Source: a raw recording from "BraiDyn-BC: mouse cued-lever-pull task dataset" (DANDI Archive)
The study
Water-restricted, head-fixed mice learn over 15 sessions to pull a lever with the right forelimb within 1 s of a tone and hold it for a water drop, while the dorsal cortex is imaged. The collection (25 mice, plus rest and sensory stimulation under anaesthesia) was made to relate cortex-wide activity to movement and learning.

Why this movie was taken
It is one routine excerpt, training day 11, not chosen for its content. Awake female VGluT1-Cre::Ai162 mouse, 208 days old; GCaMP6s in excitatory neurons, seen through intact skull as population signal, not single cells. Left panel: blue-excited fluorescence, fixed contrast. Right panel: blue minus violet dF/F against each pixel's 25th percentile in the clip, -6.9% (black) to +29.2% (white); blood-flow signals may remain on vessels. Olfactory bulbs top, visual cortex bottom, left hemisphere left. Clip 0 to 59.4 s, 199 frames, 9 raw frames averaged in each (about 0.3 s), so faster events blur. No scale. Tones: 3.9 s (successful pull, water 4.3 s), 24.7 and 58.1 s (missed). Pulling and licking also occur in many bouts outside these trials, the longest about 4 to 12 s.

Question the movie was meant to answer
Does activity across the dorsal cortex change around tones, pulls, licks and water, and if so where and when?

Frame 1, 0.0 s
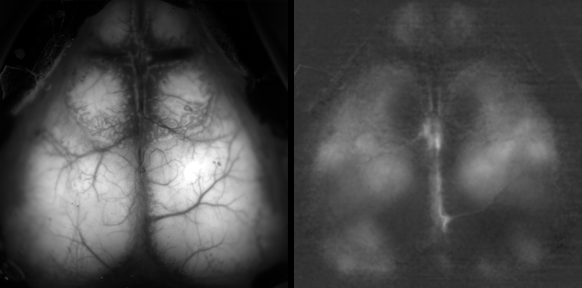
The system is the dorsal cortex of an awake mouse, where excitatory neurons carry GCaMP6s, which brightens as spiking and synaptic input raise calcium. Through the intact skull, each point sums many cell bodies, dendrites and axons, with layer 2/3 the largest single source in a comparable line (PMC7647397). Frontal motor areas lie behind the olfactory bulbs, somatosensory maps of limbs, trunk, whiskers and mouth lie further back and to the side, retrosplenial cortex flanks the posterior midline, and visual cortex is at the rear. Thalamic input, callosal links between hemispheres and arousal-related neuromodulation normally coordinate them. The experiment asks how this network changes around tones, right-forelimb pulls, licking and water.

Nearly 4 s before the first tone, the cortex is already moderately and unevenly active. Paired patches, probably limb or trunk somatosensory cortex, and bands reaching toward lateral face areas exceed their low baseline, while medial frontal and retrosplenial cortex stay near theirs. Visual cortex is more active on the left. The lever sensor records an untimed pull at 0.0 to 0.3 s and a lick at 0.2 s, so ongoing movement is the likeliest source of this largely bilateral pattern. The bright midline follows the sagittal sinus and a joining vein, so it probably reflects residual blood signal rather than neurons.

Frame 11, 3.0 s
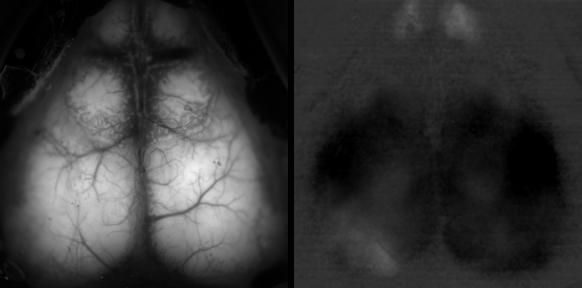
The dorsal cortex quiets in stages before the first tone, so this is a spontaneous or movement-related change, not a response to the cue. Paired somatosensory areas and the lateral face bands are strongest near 0.3 s, as the recorded lever pull ends. The bands and lateral frontal cortex drop out by 1.5 s, leaving the limb or trunk patches, and by 3.0 s most of the cortex is below its baseline, deepest in the lateral face and whisker regions of both hemispheres. Body movement also falls below the session average from 2 s. Shared thalamic, sensory and arousal drive therefore probably fell after the bout, with GCaMP6s decay smoothing the decline; delayed blood-volume change, imperfectly subtracted, could deepen the dip.

The olfactory bulbs run on a different schedule, rising by 0.9 s and fading only from 3.0 s, perhaps with sniffing. Visual cortex is also partly independent: a right patch appears around 2.1 to 2.4 s, then a left strip at 3.0 s. The sinus signal switches between bright and dark, supporting a vascular origin.

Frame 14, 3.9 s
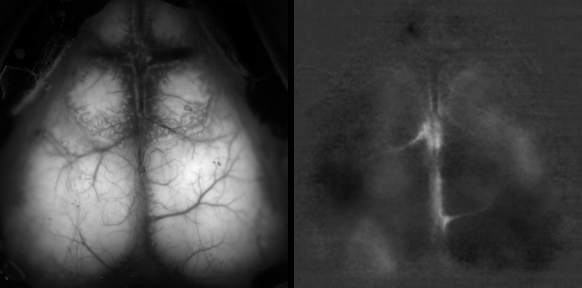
The cortex begins to climb out of its trough just before the tone, and unevenly: the right lateral face and whisker areas start to recover by 3.3 to 3.6 s, and by 3.9 s a band from there toward the frontal cortex is modestly above baseline. The matching left region recovers more slowly and stays low. The first part of this rise precedes the 3.9 s tone and so cannot be a cue response; whisker, mouth or postural movement, or rising arousal, could drive it. The 3.9 s frame itself overlaps the tone, so its frontal rise cannot be assigned either way. The right-sided lead also argues against a simple right-forelimb command, which would be expected to favour the left motor cortex.

The left visual strip peaks around 3.3 to 3.6 s, then weakens, while right posterior cortex remains low. The olfactory bulbs are still weakly active at 3.3 s and fade by 3.6 s.

At 3.9 s the sagittal sinus and its draining veins brighten abruptly, about when licking starts (first contact 4.1 s). That vessel-bound pattern is not neuronal. The brain hardly shifts, so venous blood volume probably changed: in other mice the veins draining to the sinus lose blood volume early as locomotion begins (PMC11931294), which would unmask fluorescence.

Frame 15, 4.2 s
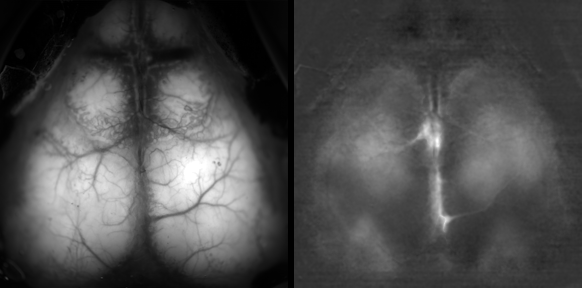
Within about 0.3 s of the tone, excitatory activity rises across sensorimotor cortex in both hemispheres, over the interval when the mouse makes its rewarded pull. The left lateral region, still below baseline at 3.9 s, catches up with the right, and probable forelimb, hindlimb and trunk somatosensory areas rise with it. The brightest left patch lies near probable forelimb cortex, as expected for a right-forelimb pull, but the right hemisphere responds almost as strongly. Pulling probably engages posture, whiskers and both limbs, with touch and proprioceptive feedback and callosal input spreading the activity.

Frontal motor cortex rises only modestly, and medial cortex, including retrosplenial areas, remains low. Right visual cortex now joins the left weakly, perhaps through arousal. Tone, movement and the pre-tone recovery overlap, so their contributions cannot be separated. Water comes at 4.3 s, so reward is unlikely to have started this rise, though frame averaging blurs that boundary.

The sinus and veins stay bright, consistent with a continuing vascular or movement signal.

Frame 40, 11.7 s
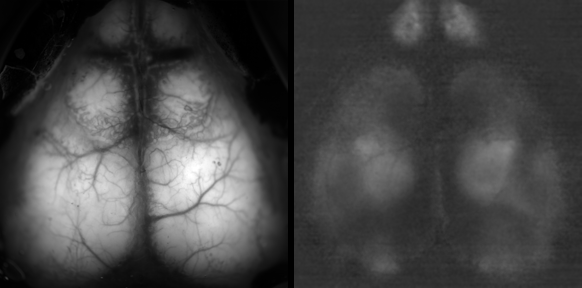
Around the water drop, excitatory activity spreads widely, peaking by 4.8 to 5.1 s, and then narrows to limb and trunk somatosensory cortex. At 4.8 s frontal, anterior face and limb areas are all strongly raised. The left forelimb patch, opposite the pulling limb, reaches about 23%, but the strongest and longest response is in probable right hindlimb or trunk cortex, about 26% from 4.8 to 6.0 s. Bracing and postural feedback probably add to reward, licking and arousal here. Visual cortex peaks later, near 6.0 s on both sides.

Frontal and lateral activity has largely fallen by 6.6 s, whereas the paired limb patches fade gradually until about 10.5 s. That outlasts GCaMP6s decay from one brief pull, so continuing sensory input probably sustains them. Pulling and licking are recorded until about 12 s, and body movement stays well above the session average to 10 s, so the same bout drives the cortex less broadly after its onset. By 11.7 s frontal and lateral areas, and a distinct probable left forelimb patch, recover weakly.

The olfactory bulbs, low at 5.4 s, rise as cortex falls, perhaps through sniffing or odour input. The sinus surge falls sharply after 4.8 s, returns briefly at 6.0 s and then fades.

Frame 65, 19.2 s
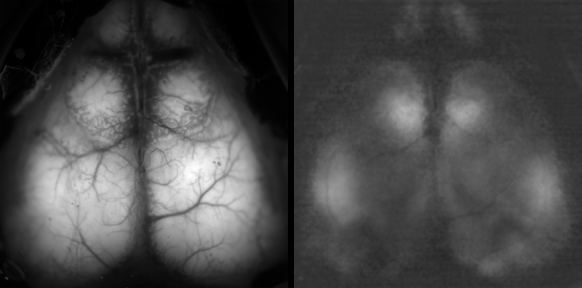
Well after the reward and with no tone playing, the cortex follows the animal's own movement bouts and then changes which areas work together. After the long pulling bout ends at 12.3 s, the paired limb and trunk areas drop out, and by 14.1 s both are below baseline, the right more deeply. They return with broader sensorimotor cortex at 15.3 to 15.9 s, during a recorded pull and licking bout, sink at 16.8 s and recover at 18.0 to 18.6 s, just after another lick and brief pull. No tone or water accompanies either bout.

By 19.2 s a different network dominates, with no pull or lick recorded: both medial frontal motor areas and both lateral, probably whisker, somatosensory areas are strongly active, while limb areas are only modestly raised. A fainter version, mainly in whisker cortex, appeared at 13.5 to 13.8 s. Whisker sensory and motor cortex are known to be connected, so whisking is a plausible cause, but whiskers were not recorded and spontaneous co-activation would look the same.

Right visual cortex peaks at 16.8 s while the left is deeply low, so the two sides can separate. The olfactory bulbs rise again as the 15.6 s activity fades and dip during the 18.0 s bout, but fall with the limb areas at 14.1 s, so the inverse relation is not strict. The sinus brightens at 15.0 and 17.7 s, as each licking bout begins.

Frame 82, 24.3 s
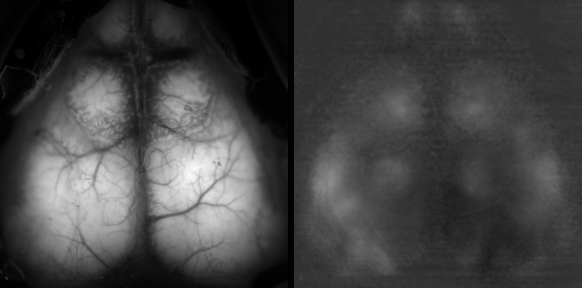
The cortex swaps its frontal-whisker pattern for a broad sensorimotor burst and then partly returns to it, all before the 24.7 s tone. By 20.1 s the lateral whisker areas have dropped below baseline and medial frontal cortex is only faintly raised. At 20.7 to 21.0 s limb, trunk, lateral frontal and anterior face areas are active in both hemispheres, while most posterior cortex stays low. This coincides with a recorded untimed pull and licks (20.1 to 20.9 s), so the animal's own movement is enough and neither tone nor water is needed. After a second, right-weighted face and limb rise at 21.9 s, the activity narrows to paired limb or trunk patches by 22.5 s, resembling the rewarded sequence after 5.4 s.

The olfactory bulbs, low at 21.0 s, peak at 22.5 s as the burst contracts, again suggesting sniffing after movement. Posterolateral, probably visual, areas rise at 23.4 s, more on the right. By 24.3 s medial frontal and whisker areas are weakly co-active again, so the coming tone meets an already changing network.

The sinus signal recurs at 20.1 to 21.0 s and at 23.4 s across different cortical patterns, and licks are recorded at both times (20.1 to 20.9 and 23.5 s). It therefore looks like a venous response linked to movement onset rather than to any one cortical pattern.

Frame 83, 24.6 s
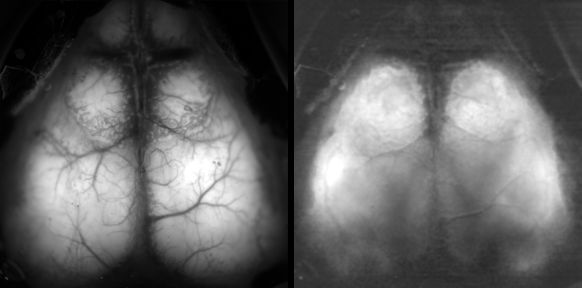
Excitatory activity surges across both frontal motor areas and both lateral face and whisker regions within one 0.3 s frame, to about 25% against about 5% in frontal motor cortex in the rewarded trial's first response. The left lateral region is brightest, retrosplenial and medial parietal cortex rise much less, and a right posterolateral, probably visual, patch is modestly raised. The weak frontal-whisker pattern at 24.3 s may have primed this network, but the new activity reaches well beyond it and engulfs the surrounding frontal cortex.

The tone comes at 24.7 s, probably within this frame's averaging window, so an auditory orienting or startle response is plausible. In other mice brief whisking with a body twitch follows tones but also occurs spontaneously (PMC13326863), so a movement starting by chance would look the same. No pull or lick is recorded here. The trial is missed, so strong frontal recruitment does not guarantee a rewarded pull.

The midline sinus stays dark relative to cortex, arguing against a venous surge. The brain barely shifts and its surroundings brighten no more than in other broad activations, so motion or a light change explains little of the surge. The olfactory bulbs stay near baseline.

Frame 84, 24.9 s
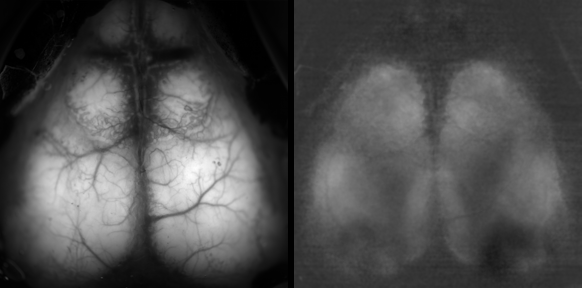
The cortex falls back to a weaker frontal-whisker network, and as the surge recedes both retrosplenial areas stand out as paired bands along the posterior midline. They had already risen at 24.6 s and simply hold at about 6% while everything around them falls. Medial frontal motor and lateral whisker areas remain co-active, stronger than at 24.3 s, while limb and parietal cortex between them is low and part of right visual cortex is below baseline.

About half of the frontal and lateral signal disappears in 0.3 s, brisk for GCaMP6s, so the underlying firing was probably very brief, and inhibition or a blood-volume change may be pulling the signal down as well. The fall alone does not mark the surge as artefact, because brain displacement and light change were both too small to produce it.

The retrosplenial rise could reflect the tone at 24.7 s, heightened arousal or movement. One missed trial cannot separate these, and the frontal-whisker pattern partly predates the cue.

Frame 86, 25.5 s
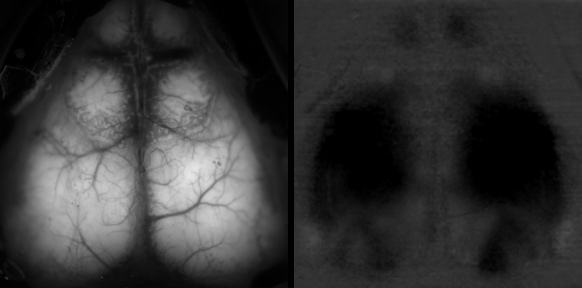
Excitatory activity collapses across somatosensory cortex in both hemispheres during the 1 s response window, when a successful pull would be expected to recruit it. The fall starts by 25.2 s in separate anterior face and limb or trunk patches, deeper on the right. By 25.5 s these merge into paired troughs at or beyond the display floor, engulfing the whisker areas that were active at 24.9 s. The drop probably reflects withdrawal of shared thalamic or movement-related drive, perhaps as the mouse goes still. Active inhibition is possible, and lagging blood-volume changes could deepen it.

Low sensorimotor activity fits the missed pull, but a similar trough at 3.0 s arose without a tone, so neither the cue nor the miss need explain it.

Medial frontal and retrosplenial cortex fade only to near baseline, making the retrosplenial rise brief. Visual cortex dips on both sides at 25.2 s, then partly recovers, leaving a low right patch. The olfactory bulbs also fall below baseline.

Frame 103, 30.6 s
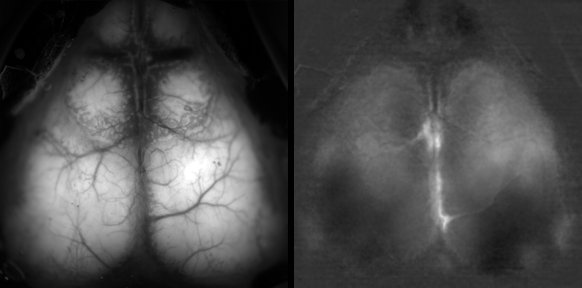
The cortex runs the same sequence twice, with no tone or water between: a deep sensorimotor trough, then a bilateral rebound as the mouse pulls and licks on its own. By 26.4 s limb, trunk and anterior face areas have recovered from the 25.5 s trough, during a recorded bout at 25.8 to 26.9 s. Activity narrows to paired limb or trunk patches by 27.3 s and fades by 28.2 s. The lateral trough returns at 29.7 s, after the stillest 2 s of the clip (body movement 0.2 of average, 28 to 30 s), and by 30.6 s broad frontal and sensorimotor activity is back, strongest on the right, with a second bout (30.1 to 31.0 s), while posterolateral areas stay low.

Before the second trough, medial frontal and retrosplenial cortex rise together at 28.8 s, and still hold at 29.7 s as lateral areas collapse. In other awake mice, cingulate cortex correlates only weakly with motor cortex (PMC5648115), so this midline system can run separately during stillness. Its rise without a cue weakens the tone explanation for 24.9 s.

The olfactory bulbs again peak after the burst, at 27.6 to 27.9 s. The sinus brightens at 25.8 and 30.0 s, when licking begins but sensorimotor cortex is still at or just leaving its trough. Movement-linked venous change is therefore likely, and it does not follow from the cortical burst.

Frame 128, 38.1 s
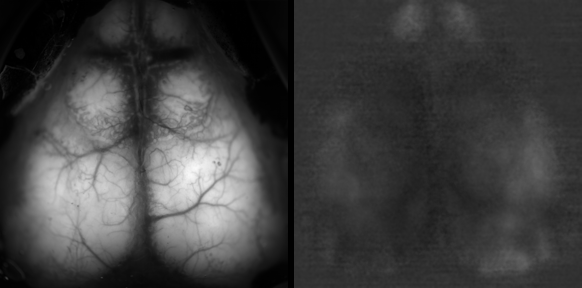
The frontal-whisker network surges again with no tone or water, and two bilateral limb-and-face bursts occur around it. After the 30.6 s burst, activity shrinks to paired limb or trunk patches by 31.8 s. Both medial frontal and both whisker areas then rise at 32.1 s and peak at 32.4 s, at about 21 and 25%, while hindlimb and trunk cortex stays near 7%. The surge opens a recorded pull and licking bout (32.2 to 33.4 s) and hands over to limb and anterior face cortex by 33.0 s. Because it takes two frames to build and the brain barely moves, motion cannot explain it; whisking or arousal as the bout begins is plausible. A second burst peaks at 36.9 s after another pull (36.0 to 36.8 s), especially on the right, and is near baseline by 38.1 s, so postural input ends sooner than after the reward.

The sinus flares at each bout's onset, at 32.4 to 32.7 and 36.0 to 36.6 s, and is already fading when limb cortex is brightest at 36.9 s. A venous or motion signal alone is therefore unlikely to produce the cortical pattern.

At 34.2 s visual cortex is active on both sides, more on the right, while both whisker areas lie below baseline; by 35.7 s posterior cortex is low, especially on the left. An arousal shift or eye movement could cause this.

The olfactory bulbs fall as the limb burst replaces the surge and peak after each burst, at 33.9 and 37.5 s; intermittent sniffing remains a guess.

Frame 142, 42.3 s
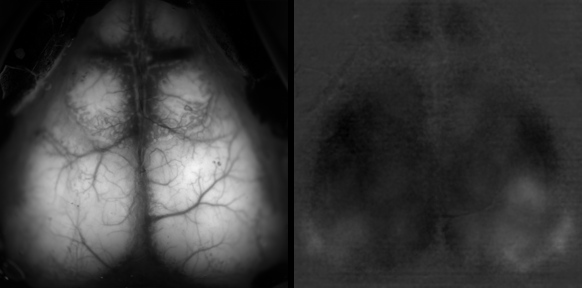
The cortex runs another trough-to-burst cycle without tone or water, again around a self-initiated bout (pull 39.4 to 40.1 s, licks 39.3 to 40.0 s). At 38.4 to 38.7 s, in a quiet interval, retrosplenial and visual cortex rise modestly while both limb areas sink. Medial frontal cortex is barely above baseline, so this only weakly resembles the midline pattern at 28.8 s. Sensorimotor activity then builds from lateral frontal, forelimb and anterior face cortex at 39.6 s, spreads to hindlimb areas in both hemispheres and left visual cortex by 40.2 s, and narrows to paired limb patches by 40.8 s. Both whisker areas stay well below their neighbours through the 40.2 s peak, so limb and mouth movement, which the sensors record, matters more here than whisking.

The sinus flares from 39.3 s, peaks at 39.9 s and has nearly faded by 40.2 s when cortex peaks. It starts with the first lick, so it marks movement onset.

The olfactory bulbs, low at 38.7 and 39.6 s, peak at 40.8 s as the burst contracts, then fall. By 42.3 s the limb patches are gone and anterior lateral areas are deeply low, while right posterolateral cortex, probably higher visual or auditory areas, stays active, perhaps through arousal or sensory input.

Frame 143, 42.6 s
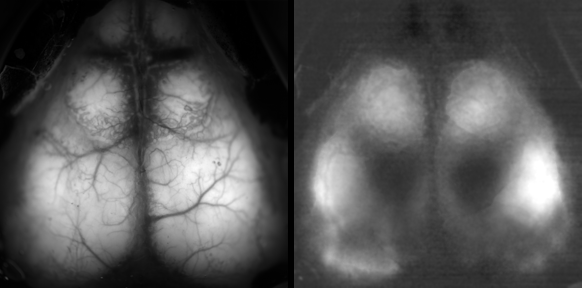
Excitatory neurons switch on the frontal-whisker network in both hemispheres within one 0.3 s frame, with no tone or water and no pull or lick recorded. Both frontal motor areas and both lateral, probably whisker, somatosensory areas surge, the right whisker area reaching the display ceiling, while hindlimb and trunk areas rise only to about baseline and forelimb areas rise modestly. This reversal of the 40.2 s burst suggests an abrupt whisking or whisker-contact bout rather than limb movement, though arousal could recruit the same linked areas.

The right-hemisphere patch at 42.3 s lies where the posterior whisker activity now peaks, so it was probably early whisker cortex rather than the visual or auditory cortex I suggested. A left posterior visual strip also rises, while the right stays weak.

The sinus stays weak and limb areas are spared, so a uniform light change cannot explain this pattern, and the brain hardly shifts. Its likeness to 24.6 and 32.4 s weakens a cue explanation for the first of these. Unlike the 32.4 s surge it comes without licking or pulling, so the network does not need those movements. The olfactory bulbs remain low.

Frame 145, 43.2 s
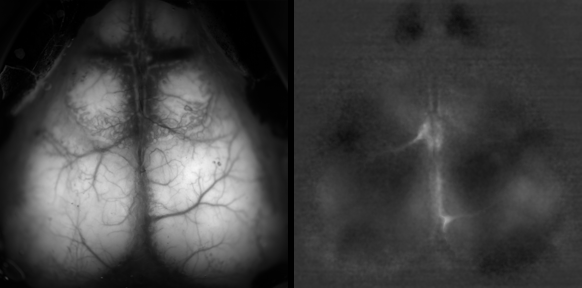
The frontal-whisker network switches off almost as quickly as it came on, so this was a single brief event rather than a sustained state. Both frontal motor and whisker areas lose about a third to a half of their signal by 42.9 s, and by 43.2 s only a weak posterior patch remains in right whisker cortex. The left visual strip fades too, while right visual cortex dips below baseline and the limb areas stay low. Shared whisker or arousal drive probably ended.

A halving in roughly 0.3 to 0.5 s is fast but near what GCaMP6s can follow after brief firing, and no displacement of the brain accompanies the peak. The rise and fall therefore read as a short population discharge rather than as motion or a light shift.

The sinus and joining veins brighten slightly at 42.9 s and more at 43.2 s as cortex fades, when a new licking bout begins (43.3 s). The venous signal thus belongs with the coming movement, not with the frontal-whisker event, and remains a fair onset marker. The olfactory bulbs stay below baseline.

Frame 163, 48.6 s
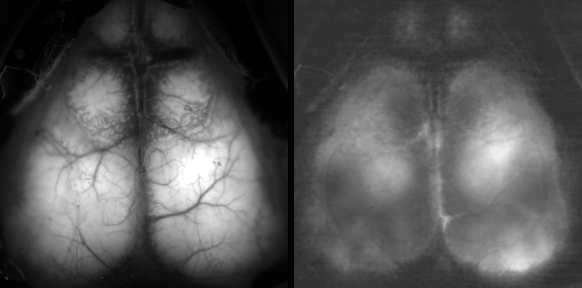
Excitatory activity moves from sensorimotor to visual cortex and back, with no tone or water. Frontal, anterior face and limb areas fire together by 44.1 s, during a recorded pull and licking bout (43.3 to 44.4 s), and narrow to paired limb patches at 45.0 s as the olfactory bulbs rise. Visual cortex, low until then, activates abruptly on both sides at 45.6 s, to about 14%, while lateral face areas fall. After a dip at 46.2 s the two sides part: right posterolateral visual cortex reaches the display ceiling by 46.8 s and stays there until about 48.3 s, while the left fades. Bands beside the midline, probably retrosplenial, stay raised throughout; they are known to link with visual cortex.

This is the clip's strongest visual event so far, lasting too long for one brief discharge. It falls mostly in one of the stillest intervals (body movement 0.3 of average, 46 to 48 s), so limb movement is an unlikely cause. Eye movement, visual input or spontaneous activity during stillness could drive it; the right bias might mean more left-eye input.

At 48.6 s sensorimotor cortex fires again, strongest on the right, with a new pull and licking bout from 47.6 s, as visual activity shrinks. The sinus brightens at 43.2 and 47.7 s, close to the onset of licking each time, before the cortical bursts peak.

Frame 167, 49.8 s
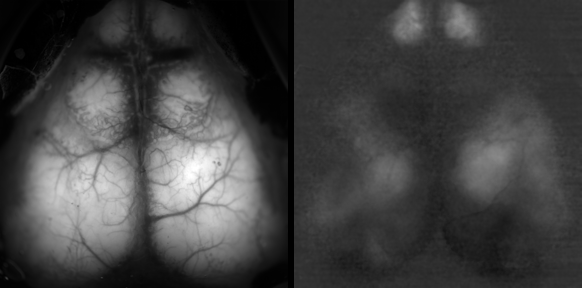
The sensorimotor burst peaks as the recorded pull and licks end (48.8 s) and then shrinks, as after earlier bouts, to paired limb or trunk somatosensory patches, with no tone or water. Right limb cortex is brightest at 48.9 s; frontal and anterior face areas lose most of their signal by 49.5 s, and by 49.8 s the limb patches remain, dimmer and still stronger on the right. GCaMP6s decay stretches this tail, and postural or touch input may outlast the movement command. Both whisker regions stay only weakly active and change little, so this bout is again mainly limb and mouth.

Right visual cortex falls steadily from its ceiling at 48.3 s to below baseline by 49.8 s, so the drive to it has ended. The undershoot could be reduced firing, or blood volume lagging the strong activation.

The sinus signal falls sharply by 48.9 s, before the burst fades, again fitting movement onset. The olfactory bulbs begin to rise from 48.6 s and peak at 49.5 to 49.8 s, while the limb areas are still active, so they follow the burst rather than strictly oppose it.

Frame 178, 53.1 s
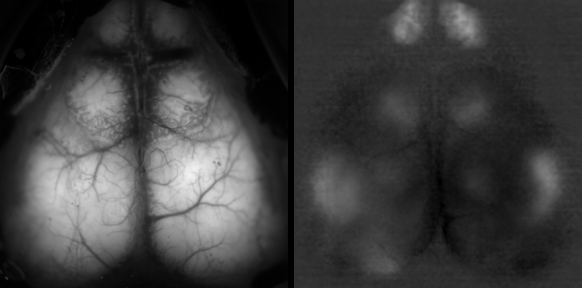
The cortex alternates between two networks, with no tone or water: the frontal-whisker network appears on either side of another limb-and-face burst. After a trough at 50.4 s, deepest in visual cortex on both sides, medial frontal and lateral whisker areas rise at 51.0 s while limb areas stay low. By 51.6 s frontal, anterior face and limb cortex fire together as posterior whisker cortex drops, then shrink toward right-dominant limb patches at 51.9 s. The sensors record licks at 51.1 to 51.6 s and a brief pull at 51.6 s, so limb and mouth movement accounts for this burst. Whisker cortex returns at 52.5 s, with no pull or lick, and by 53.1 s both whisker areas and both medial frontal areas stand out over low limb cortex. A switch to whisking is plausible, but whiskers were not recorded.

Whisker activity builds gradually here with the sinus dark, while medial frontal activity holds at only 3 to 5% and stands out because its surroundings fall. This slow, weak form shows that the network can be engaged without an abrupt event.

The sinus flares at 51.0 to 51.3 s, as licking starts and before the burst. The olfactory bulbs recover as it ends and stay active alongside whisker cortex; mice are known to couple sniffing and whisking, yet the bulbs were weak at 51.0 s.

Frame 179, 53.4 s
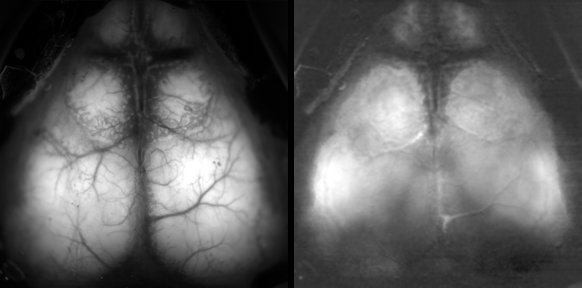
The frontal-whisker network that was weakly active at 53.1 s erupts within one 0.3 s frame, with no tone or water but just as a recorded pull and licking bout begins (53.5 s). Both frontal motor areas and both whisker somatosensory regions surge, strongest on the left, where whisker cortex reaches the display ceiling; activity also extends into limb and parietal cortex. Visual cortex does not join: the left posterior patch fades and the right stays low. An abrupt whisking, facial or startle-like movement could recruit this network, perhaps with an arousal surge.

This resembles 24.6, 32.4 and 42.6 s. Three of the four surges lack a tone, further weakening a cue explanation at 24.6 s. Two of them, at 32.4 s and now, open a pulling and licking bout, and two come without one, so no single recorded movement accounts for them all.

Sparing of posterior cortex argues against a uniform light change, and the brain shifts too little to produce the rise. The posterior sinus and its right tributary brighten, as at 32.4 s when licking and pulling also began, consistent with movement-linked venous change. The olfactory bulbs dim, ending their pairing with whisker cortex.

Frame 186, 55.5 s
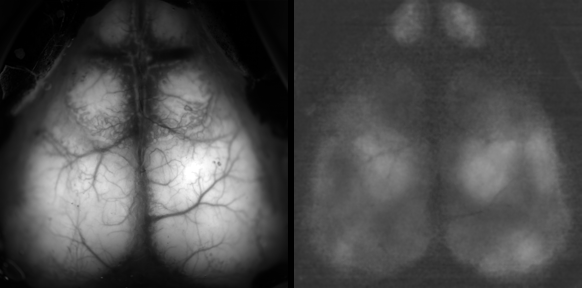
The frontal-whisker surge gives way within about a second to limb and face somatosensory cortex, with no tone or water, as the recorded pull and licking bout continues to 54.8 s; the surge therefore opened a movement bout. Frontal and whisker activity falls by about 30% by 53.7 s and again by 54.0 s, a rate ordinary GCaMP6s decay can explain once firing stops, while limb cortex holds its level. By 54.6 s medial frontal and left posterior whisker cortex are low, while limb areas and right lateral face cortex stay active. Similar handovers followed 32.4 and 42.6 s, but 24.6 s led into a trough, so it is not obligatory.

The left limb activity resolves into a small anterolateral patch, probably forelimb, and a larger one behind, probably hindlimb or trunk. The right stays stronger, so right-forelimb pulling cannot be the sole drive.

The sinus is bright from 53.4 to 54.6 s, during the bout, and is gone by 55.2 s. As before, the olfactory bulbs, lowest at 54.3 s, rise as the burst contracts. Visual cortex, near baseline at 54.0 s with a low right posterolateral patch, recovers into posterolateral patches by 55.2 s, stronger on the right, perhaps through eye movement or arousal.

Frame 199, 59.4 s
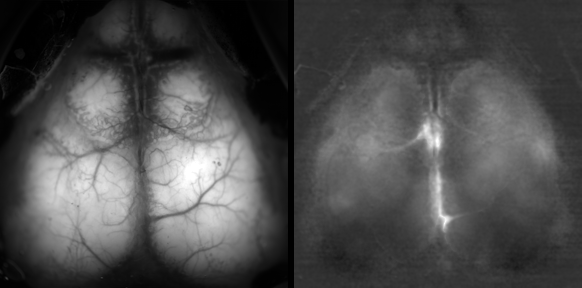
The second missed tone (58.1 s) reaches a cortex already deep in a sensorimotor trough, in a quiet interval (body movement 0.5 of average, 56 to 58 s). Limb areas sink below baseline by 56.7 s, while visual and whisker cortex are active on both sides. By 57.6 s whisker cortex has collapsed too and the olfactory bulbs have faded, leaving paired retrosplenial bands that had strengthened by 57.0 s. The trough is deepest at 57.9 s. The bands barely change at 58.2 s, so the tone did not start them, which weakens a cue explanation at 24.9 s again.

Whisker cortex returns by 58.8 s, strongest on the right, with limb areas still low. The tone may have triggered whisking or orienting, but similar events occurred without one. Frontal and lateral sensorimotor cortex rise broadly only at 59.1 to 59.4 s, at or after the end of the response window, together with recorded licks (59.0 to 59.3 s) and a pull (59.2 to 59.4 s), too late for reward. The sinus flares from 59.1 s, as in the other bouts.

The two missed tones met different cortical states and led to different sequences, whereas the untimed bursts look alike. In this clip, ongoing state and the animal's own licking and pulling therefore seem to shape activity more than the tone does.

